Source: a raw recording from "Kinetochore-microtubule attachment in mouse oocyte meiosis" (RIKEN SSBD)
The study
The authors ask how the stability of kinetochore-microtubule attachments is controlled in space and time during meiosis I, examining Aurora B/C kinase, the phosphatase PP2A-B56, BubR1, Cdk1 and the stretching of bivalents (paired homologous chromosomes).

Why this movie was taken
It is one of several recordings of oocytes imaged around treatment with AZD1152, an Aurora B/C inhibitor. The archive says the drug was added 3 h after nuclear envelope breakdown. The file name includes "AZD", but the frame of addition is not recorded and the set may include untreated controls, so this oocyte's treatment is not certain. It is one of two recordings from the session, probably consecutive parts. Left panel: confocal fluorescence, maximum projection of 17 planes 1.5 µm apart; green, mEGFP-CENP-C (kinetochores); magenta, H2B-mCherry (chromosomes). Right panel: transmitted light, middle plane only. 0.119 µm per pixel, field 30 µm. 150 frames about 5.14 min apart, 0 to 766.5 min from the first frame, whose stage is not recorded; 38 are missing and black. The projection hides depth; microtubules are not labelled. Whole-field jumps are probably re-centring. Images are smoothed, with fixed contrast and uncorrected bleaching.

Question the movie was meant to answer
How do chromosome and kinetochore positions change over time in an oocyte from the Aurora B/C inhibitor experiment, and does chromosome segregation occur?

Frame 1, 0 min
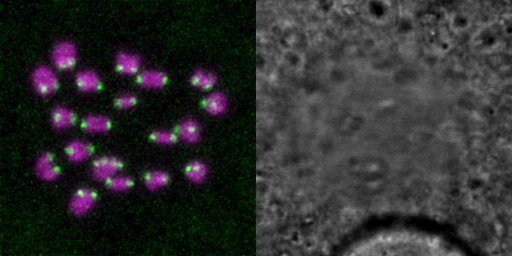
This is a mouse oocyte in meiosis I, where 20 bivalents, each a pair of homologous chromosomes joined by crossovers and arm cohesion, must be pulled apart as homologues. Sister kinetochores normally act together, so each bivalent presents one kinetochore pair to each pole. The oocyte lacks centrioles and builds its spindle from many microtubule organizing centres, and stable attachments form only gradually. Aurora B/C phosphorylates kinetochore proteins and destabilizes attachments, while PP2A-B56, recruited through BubR1, opposes it. AZD1152 asks what happens when that destabilizing activity is lost, but whether this oocyte received it is uncertain.

The oocyte still holds its homologues together: about 19 separate H2B masses are visible, close to 20 allowing for overlap, and most carry CENP-C at two sites. The bivalents lie scattered over about 20 µm with no metaphase plate. Several are elongated with CENP-C at opposite ends, as expected under opposing pulls, though bivalent shape alone could produce this. Others look rounder, perhaps because they are tilted in the projection. The chromosomes occupy a granule-poor region in transmitted light, probably the forming spindle area. This fits prometaphase after nuclear envelope breakdown, but microtubules are unseen, so attachment remains an inference.

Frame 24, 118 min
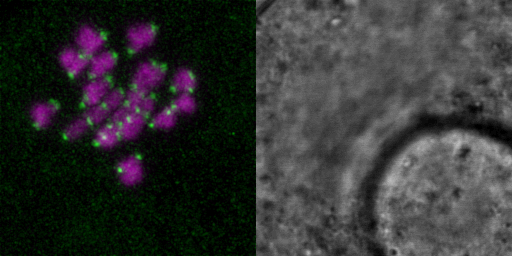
The bivalents align to one axis and many stretch, probably because a bipolar spindle now pulls homologous kinetochores in opposite directions. By 21 min many lie nearly parallel with CENP-C at their two ends, and by 41 min some kinetochore pairs span about 5 µm, against roughly 3 µm at the start. This strengthens the earlier inference of opposing pulls. The shared axis then tilts by about 25° through 77 min. A large smooth sphere in the cytoplasm, probably an injected oil droplet, swings round the chromosomes in the same direction by a similar angle, so the whole oocyte or its cytoplasm probably turns, rather than the spindle alone.

By 118 min the bivalents crowd into an overlapping cluster, many look shorter, and two lie apart. This could mean weaker pulling, or congression seen with the axis tilted in depth; the projection cannot separate these. Several peripheral bivalents stay rounder, so stretching is uneven. No homologues segregate: discernible bivalents still carry CENP-C on both sides, and no two sets move apart. Neither the order nor the shortening shows whether Aurora B/C is inhibited.

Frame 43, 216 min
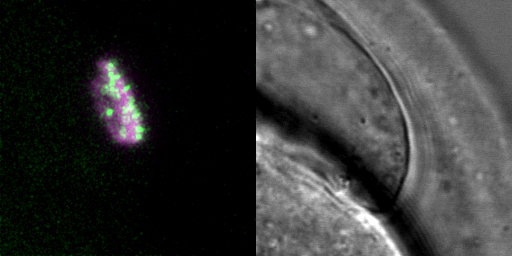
The oocyte has entered anaphase I, and its homologues have segregated. Through 175 min CENP-C still sits on opposite sides of most discernible bivalents, but by 180 min two chromosome sets of similar size lie about 16 µm apart, and by 185 min about 23 µm. Cohesion holding the homologues together was therefore lost within about 5 min, presumably by APC/C-driven separase activation. In both sets at 180 min, many chromosomes carry CENP-C, often as closely spaced spots, on the side away from the other set, as expected if paired sister kinetochores lead poleward.

One set then packs into an oval cluster at 201 min and a narrow mass about 11 µm long at 216 min. It appears to lie inside a rounded compartment beside a larger cell, probably the first polar body; the other set is then out of view. Chromosomes overlap in both sets, so segregation accuracy cannot be judged.

No tight plate is visible before anaphase: at 175 min the bivalents still fill a cluster about 15-18 µm across. Aurora B/C inhibition can weaken checkpoint arrest in other experiments, but the projection and uncertain treatment prevent that conclusion here.

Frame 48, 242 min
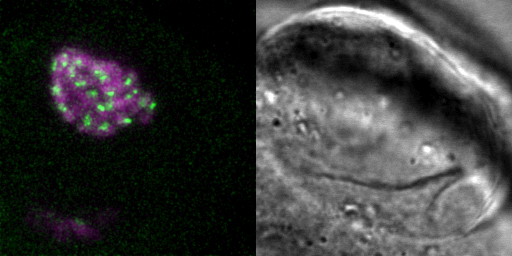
The homologues remain segregated, and the second set now comes back into view: a dimmer, band-like H2B mass with little CENP-C lies about 15 µm from the bright set. A membrane boundary separates the two in transmitted light, supporting the earlier reading that one set went into the polar body and the other stayed in the oocyte. The second set probably looks faint because it sits near the edge of the imaged depth, so its chromosomes cannot be counted.

The polar-body set stays narrow, about 5-6 µm wide, through 226 min, then broadens to about 8 µm by 237 min and to a disc about 13 by 10 µm by 242 min. The cell boundaries change orientation over the same frames, so the polar body probably rolled and turned a flat chromosome plate from edge-on to face-on. Some chromosome spreading could add to this. Its roughly 25 CENP-C spots, some closely paired, fit 20 chromosomes with sisters still together. Overlap prevents an exact count, and the treatment remains unresolved.

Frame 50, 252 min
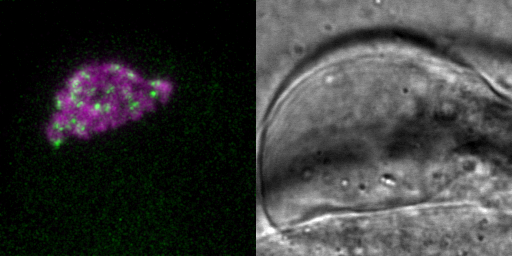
The polar-body chromosomes stay together as one mass, but the set keeps reorienting. CENP-C still marks many separate sites, several as close doublets, consistent with sister kinetochores remaining paired after meiosis I. The outlines of single chromosomes are hard to separate. This is about 70 min after anaphase, when oocytes elsewhere pass through interkinesis with partial decondensation (PMC6680117), but overlap would look the same. No rounded, smooth nucleus has formed, and mouse oocytes normally go from meiosis I to meiosis II without S phase or a lasting interphase nucleus.

The plate becomes upright and about 14 µm long at 247 min, then lies obliquely, about 16 by 8 µm, at 252 min, with a CENP-C-bearing chromosome or small group protruding at each end. The membranes also shift, so the compartment is probably still rolling; loosening of the set could add to this.

The chromosomes lie inside a smooth dome nearly 30 µm wide, bounded from the larger cell by a distinct membrane, supporting polar-body extrusion, though the dome may be flattened. The oocyte's set has left view, probably through re-centring, so its fate and the treatment remain unknown.

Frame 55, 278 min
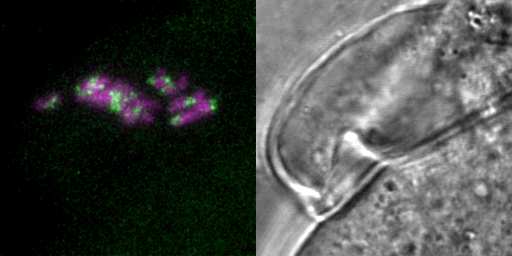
The chromosomes in the polar body are losing their arrangement as one plate and dispersing. The set stays in one piece through 262 min, about 17 µm long and still tilting, but by 273 min several chromosomes have loosened from both ends and it spans about 22 µm. By 278 min gaps separate a main mass from one small body on one side and two groups on the other. Rotation alone is an unlikely explanation for this. It favours the loosening I had treated as secondary at 252 min, although rolling may help expose the gaps.

CENP-C marks every fragment, and H2B remains condensed, so no interphase nucleus is forming. The uneven groups do not resemble two sister sets separating in anaphase II. The timing, about 95 min after anaphase, is close to when oocyte chromosomes elsewhere individualize and move apart on entering prometaphase II (PMC6680117), so residual microtubules in the polar body may be pulling on them. Alternatively, its changing shape may be spreading them.

The polar body also deforms: its margin next to the oocyte buckles at 273 min and lifts into a wedge-shaped fold or gap by 278 min, probably through cortical contraction or partial detachment.

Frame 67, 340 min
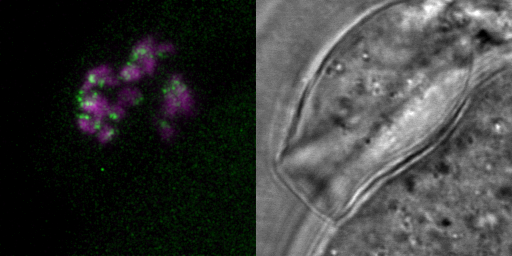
The polar body undergoes a cycle of stretching and rounding, and its chromosomes scatter and regather with it. By 288-293 min a curved membrane seems to divide it into a smooth lobe holding the main chromosome group and a granular part carrying two outlying chromosomes. By 298 min the chromosomes are strung along the oocyte surface over at least 35 µm, reaching both edges of the field. The polar body is flattened by then, and at 314-319 min its outer margin carries a deep notch between two lobes, probably from cortical actomyosin contraction. As it rounds up, the chromosomes draw in to about 24 µm at 329 min and 14 µm at 340 min.

This reversibility favours cell deformation over a lasting anaphase-like separation, although rolling may shorten the final projection. Microtubules could still contribute: the two outlying chromosomes at 288 min have CENP-C toward their outer ends, as if kinetochores were leading, but orientations elsewhere are mixed.

H2B stays condensed, and the clusters at 340 min are unequal, so no meiosis II-like division or nucleus formation is evident. A pale gap, probably perivitelline space, now lies between polar body and oocyte. The oocyte's own set remains unseen.

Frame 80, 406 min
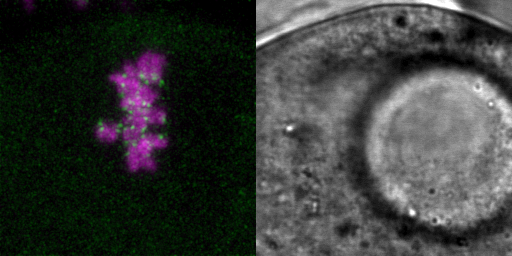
The oocyte has gathered its own retained chromosomes into a metaphase II-like plate, glimpsed as a dim patch at 396 min and now revealed because the field has shifted onto it. H2B stays condensed in a band about 14 µm long and 5-6 µm wide, with many CENP-C spots, as expected if a meiosis II spindle is aligning chromosomes whose sisters are still together. One end of the plate lies near the cortex and the other points inward, so the unseen spindle probably runs roughly parallel to the surface, as is typical in mouse. One chromosome sits beside the plate, perhaps misattached; this does not establish Aurora B/C inhibition.

In the polar body, the chromosomes spread again to about 30 µm by 376-386 min and draw in to about 21 µm by 396 min. The cell thins only from about 17 to 14 µm, and not clearly until after the chromosomes have spread, so deformation explains this second cycle less well than the first.

The large smooth sphere beside the plate, nearly 20 µm wide, was already next to the chromosomes before anaphase. It is probably an injected oil droplet, since other oocytes in the experiment carry a similar sphere from before the chromosomes condense.

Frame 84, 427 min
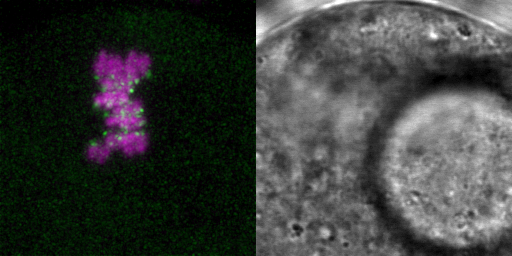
The oocyte keeps its retained chromosomes in one metaphase II-like array, while individual chromosomes still move in and out of it. The chromosome beside the plate stays roughly 4 µm from the plate's axis at 412 min, sits farther out, near 6 µm, at 417 min, then meets the plate's inner end by 427 min. A second chromosome juts from the opposite side at 412 min and is less exposed afterwards, and a cleft near the cortical end at 417 min closes by 422 min. Such excursions could mean attachments still being adjusted, but in other mouse oocytes congression ends about 150 min after anaphase I and attachments are then stable, with over 20% merotelic or lateral (PMC6680117). This oocyte is about 245 min past anaphase, so a persistent faulty attachment or tilting in the projection is at least as likely.

No anaphase II occurs: H2B stays condensed, the array remains about 13 µm long, and CENP-C does not split into two departing sets. Mouse eggs normally arrest here, held by Emi2 inhibition of APC/C.

The plate and the large sphere shift about 4 µm relative to each other. They overlap in projection, so they probably lie at different depths while the oocyte rolls. Treatment remains unresolved.

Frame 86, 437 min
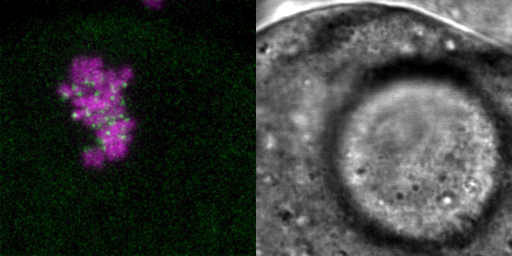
The oocyte still holds its retained chromosomes in one metaphase II-like array, about 13 µm long, with no departing sister sets. Alignment remains imperfect: the chromosome that met the inner end at 427 min has not merged, and at 432 min it shows a gap in H2B bridged by CENP-C spots.

Its CENP-C faces the array while its H2B mass points away. H2B at the array's cortical end likewise extends beyond most CENP-C spots. Mouse chromosomes are telocentric, so kinetochores are probably held among spindle microtubules while the long arms splay outside. Some apparent outliers may therefore be attached chromosomes with projecting arms. By 437 min the array is oblique, and another CENP-C-bearing chromosome juts from its side, which could be real movement or altered tilt.

The large sphere shifts about 3 µm relative to the array, consistent with continued rolling. Condensed H2B also appears just beyond the oocyte margin, probably a polar-body chromosome re-entering view.

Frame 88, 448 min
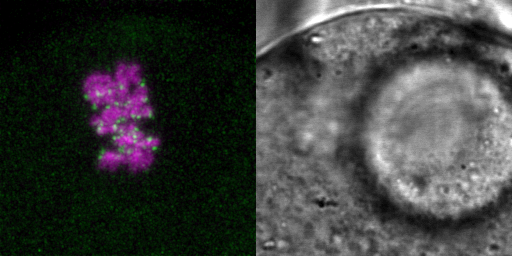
The oocyte's inner outlying chromosome now lies against the metaphase II-like array. The chromosome projecting at 437 min no longer stands apart at 442 min, when that end forms one continuous H2B mass. At 448 min a lobe sits there again behind a shallow cleft, but remains joined to the array, so incorporation is incomplete or tilt alters the view. Late attachment correction could draw it in, but tilt alone could produce the same change.

The array stays about 13 µm long but looks broader and more ragged by 448 min, with CENP-C along both flanks as well as inside. Kinetochores facing opposite poles could produce this, but sister pairs cannot be traced, and a tilted plate would look similar. H2B remains one condensed group, so there is still no anaphase II.

The large sphere moves roughly 3-4 µm closer to the cortex relative to the array, whose cortical end keeps its distance. Continued rolling or cytoplasmic drift could explain this. Treatment remains unresolved.

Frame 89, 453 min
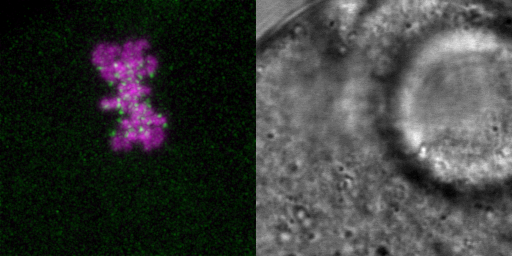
The oocyte still holds its chromosomes in one metaphase II-like plate, now probably turned closer to edge-on. The array stays about 13 µm long, but its middle narrows to about 4 µm while both ends remain about 7 µm wide. A disc turning about its long axis would narrow in the middle this way without shortening, so the broad, ragged look at 448 min was probably partly tilt. Real tightening of the central chromosomes could also contribute.

The flared ends support the earlier arm-splaying idea: H2B lobes extend beyond most CENP-C spots at both ends, as if kinetochores are held within the spindle while long arms spread outside. One chromosome projects about 2 µm from the middle with CENP-C signal on it, so it may be slightly misaligned, or newly exposed by the turn.

The sphere moves roughly 2-3 µm farther from the array, consistent with rolling. No sister sets depart, so metaphase II-like arrest continues.

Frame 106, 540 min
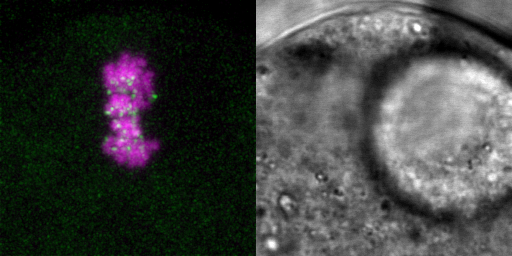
The oocyte stays in its metaphase II-like arrest, with one condensed array about 13-14 µm long, while individual chromosomes keep shifting at its flanks. The narrowing at 453 min is not lasting: chromosomes jut from both sides by 494 min, making the array up to about 10 µm wide, and one stands off the inner half at 509 min. By 540 min the flanks are smoother and the inner waist is only 3-4 µm wide. CENP-C accompanies several of these projections. Rolling would alternately expose and hide such chromosomes; changing attachments could add to it, but nothing here reports them.

No two sister sets depart, about 360 min after segregation was first seen. The array borders a granule-poor zone, consistent with an unseen spindle excluding organelles.

At 468 min, H2B lies in a flattened granular cap on the oocyte, probably the polar body. The sphere keeps its size but shifts about 4 µm toward the array between 525 and 540 min, consistent with rolling or drift. None of this reveals Aurora B/C status.

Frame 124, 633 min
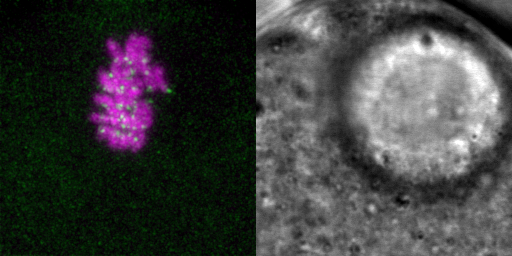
The oocyte holds its retained chromosomes in a metaphase II-like arrest, with no departing sister sets about 450 min after segregation was first seen. The array stays about 14 µm long, but its narrow waist is gone by 571 min; its inner end tapers at 602 min, then broadens again, and by 633 min most of the body is about 7 µm wide. Repeated reshaping without lasting elongation fits rolling plus local chromosome movement within a maintained spindle.

At 633 min, one chromosome juts from the flank nearest the sphere's centre with CENP-C at its outer tip. Here the kinetochore seems to lead, unlike the outward-pointing arms described earlier, so unbalanced pulling toward one pole is plausible, though tilt could mimic it. A bright CENP-C spot also lay on this flank in earlier frames, possibly the same chromosome.

The sphere shifts about 3 µm toward the array and now overlaps nearly all of it in projection, supporting different depths. Treatment remains unresolved.

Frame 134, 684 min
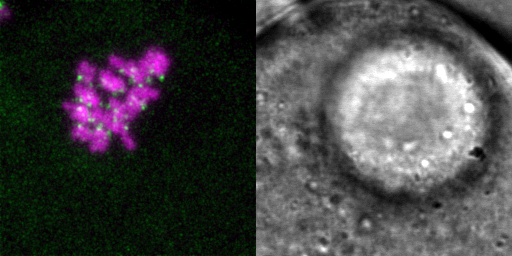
The oocyte's retained chromosomes open from a compact array into a looser one, though they do not divide into two sister sets. The array is still about 14 by 9 µm at 643 min. By 669 min a cleft enters its middle, and by 684 min it is about 12 µm wide with gaps between chromosomes, while its length stays near 15 µm.

Several outer chromosomes now have CENP-C toward the interior and H2B projecting outward. This is the rosette expected if a metaphase plate with kinetochores inside and arms splayed outside turns face-on. Widening at nearly constant length is what a disc turning about its long axis would show, so tilt probably explains much of the broadening, but real loosening, as in a weakening spindle, could add to it.

Individual chromosomes also shift: one stands off the flank away from the sphere at 648 min and is no longer separate by 669 min, while the flank projection seen at 633 min is gone by 643 min. The V shape at 674 min stays joined at the inner end, so it does not resemble anaphase II. Condensed H2B with CENP-C reappears beyond the oocyte margin, probably from the polar body. Treatment remains unresolved.

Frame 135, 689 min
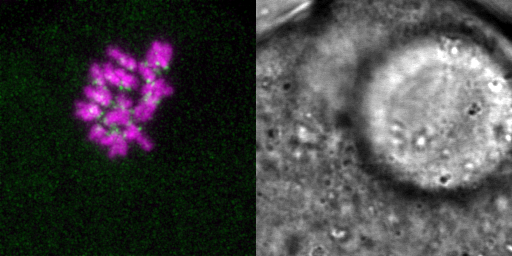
The oocyte keeps its chromosomes in a single metaphase II-like array, now seen even more face-on as an open rosette. The array changes only modestly, to about 11 by 14 µm, but a gap deepens from one end and sets off a curved row of chromosomes from the larger remainder. This is not anaphase II: the two parts are unequal, remain joined at the opposite end, and carry much of their CENP-C toward the interior or the gap. Departing sisters should instead lead outward with their kinetochores.

Many single chromosomes are now distinguishable, with long H2B arms radiating outward, which strengthens the arm-splaying interpretation. The gap could be a plate tilting further, or a real lapse in lateral cohesion of the plate, perhaps from a weakening spindle.

The large sphere moves roughly 3 µm away from the array, and the granules over it change position, fitting continued rolling or cytoplasmic drift. A smooth, granule-poor patch appears beside it, partly overlapping the array, possibly the spindle region.

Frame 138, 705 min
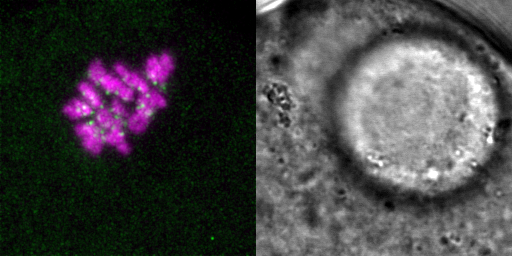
The oocyte still holds its chromosomes in one metaphase II-like rosette, and the gap that opened at 689 min is closing at its outer end. The gap persists at 694 min, but by 700 min chromosomes bridge its mouth, and by 705 min only a small central space remains there. The curved row is now joined to the rest at that end, while a narrow cleft appears near the formerly joined end. This shifting of gaps weakens my suggestion that the plate was losing lateral cohesion; changing tilt or minor chromosome rearrangement within a maintained spindle fits better.

The rosette stays about 11 by 15 µm, and its CENP-C remains mostly interior with H2B arms outward, so sister sets are not departing.

A granule cluster, probably the same one, travels about 6 µm between 694 and 705 min, and the sphere moves about 2 µm toward the array, supporting rolling or cytoplasmic flow. Condensed H2B with CENP-C, probably polar-body chromosomes, reappears briefly at 694 min. Treatment remains unresolved.

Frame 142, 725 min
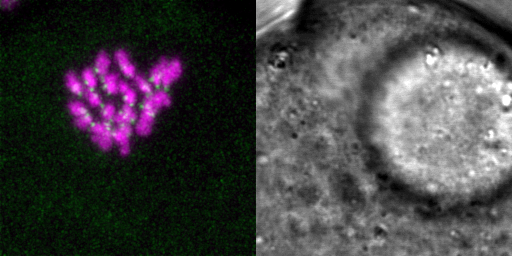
The oocyte still holds its chromosomes in one metaphase II-like array, now seen so nearly face-on that its individual members separate. At 725 min, roughly 18-20 H2B bodies are discernible, close to the 20 expected, with about 35 CENP-C spots, which fits sister kinetochores now resolving as two per chromosome. A clump on the sphere side prevents an exact count, so accurate segregation cannot be confirmed. Many outer chromosomes carry CENP-C inward and point their arms outward, while others lie inside the ring, further supporting kinetochores held within the spindle with arms splayed outside.

The central space widens to about 2 µm by 720 min, ringed by chromosomes bearing CENP-C, then becomes less distinct by 725 min. Because the array stays about 12-14 µm across, tilt and small rearrangements explain the clearer spacing better than dispersal. No sister sets depart, about 545 min after segregation was first seen.

The sphere moves roughly 3 µm away, and polar-body H2B probably re-enters view, fitting continued rolling or cytoplasmic drift. Treatment remains unresolved.

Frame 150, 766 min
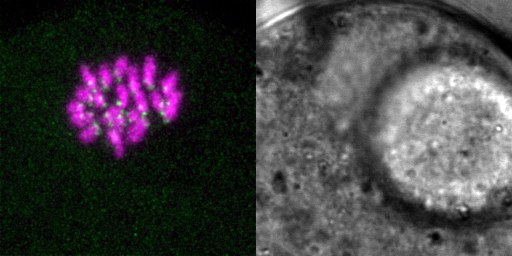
The oocyte ends the recording with its retained chromosomes still in one metaphase II-like array. They remain condensed and joined in a group about 12-14 µm across, with no departing sister sets roughly 585 min after homologue segregation was first seen.

Within that stable outline, individual chromosomes keep rearranging. The clump nearest the sphere resolves into separate elongated bodies by 741 min. By 746-751 min many chromosomes lie nearly parallel in rows, with long arms directed toward the cortex, so a simple radial rosette no longer describes the whole array; a tilted plate fits better. By 761 min a cleft sets off a few chromosomes on the sphere side, but they stay nearby, and one chromosome still projects from the edge away from the cortex. Minor movements within a maintained spindle, plus tilt, explain this better than anaphase.

A granule-poor patch overlaps the cortical half of the array, possibly the unlabelled spindle. Thus homologues segregated and sisters did not, but Aurora B/C status remains unresolved.

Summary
Opposing spindle pulls separate homologues in meiosis I, then a second spindle holds sister chromatids together until fertilization. At 0 min this oocyte held about 19 visible bivalents, most with CENP-C at two sites and none on a plate. By 21-41 min many shared one axis and had stretched to about 5 µm between kinetochores, as expected under bipolar tension. By 118 min they crowded together. Homologues segregated between 175 and 180 min, presumably through APC/C and separase, and the two sets moved from about 16 to 23 µm apart by 185 min. One set entered a large polar body, where its chromosomes dispersed from about 273 min, around when oocytes elsewhere enter prometaphase II (PMC6680117), then regathered and spread again up to 396 min as that cell changed shape. The oocyte's own set was glimpsed at 242 and 396 min and seen clearly by 406 min as a metaphase II-like array. It remained one condensed group to 766 min, while individual chromosomes shifted and the array probably tilted. No second division occurred, consistent with Emi2-dependent arrest (PMC1794241). The spindle and forces are inferred because microtubules were unlabelled.

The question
The movie answers this partly. It clearly shows homologue segregation: CENP-C-bearing bivalents are together through 175 min, two sets are apart at 180 min with kinetochores leading in both, and a membrane separates them at 242 min. Kinetochores occupied opposite bivalent ends before anaphase; later, many lay inside the metaphase II-like array with H2B arms outward (684-766 min). Sisters did not separate into two sets by 766 min. Accuracy is unknown: overlap, depth and missing frames prevent tracing homologues, and the 18-20 bodies with about 35 CENP-C spots at 725 min cannot exclude errors. Because drug exposure and its timing are uncertain, the movie cannot show what Aurora B/C inhibition did; the three companion recordings checked stop in prometaphase I, so they give no control for anaphase.

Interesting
1. The oocyte entered anaphase I without a tight plate visible beforehand, even 5 min earlier. This could reflect premature checkpoint silencing, but a tilted plate is equally possible; confidence is low. Depth-resolved imaging with labelled spindle and Mad2, in known treated and control oocytes, would test it.

2. Polar-body chromosomes spread and regathered twice. The first time the cell clearly flattened, lobed and rounded with them; the second time it thinned only from about 17 to 14 µm, and not clearly until after they had spread. Cortical contraction probably contributed, but residual spindle forces may too; I am moderately sure of the coupling, less of the cause. Blocking myosin II or depolymerizing microtubules after extrusion would separate them.

3. Metaphase II-like chromosomes kept shifting for hours. In other mouse oocytes attachments are stable by metaphase II, with over 20% merotelic or lateral (PMC6680117), so rolling plus persistent faulty attachments, or an ageing spindle, may explain it better than active correction; confidence is moderate for local movement, low for cause. Three-dimensional kinetochore tracking with labelled microtubules, followed by a cold-stability assay, would distinguish tilt from unstable attachment. The large sphere is probably an injected oil droplet, since it is present from 0 min and companion oocytes carry one from before the chromosomes condense.

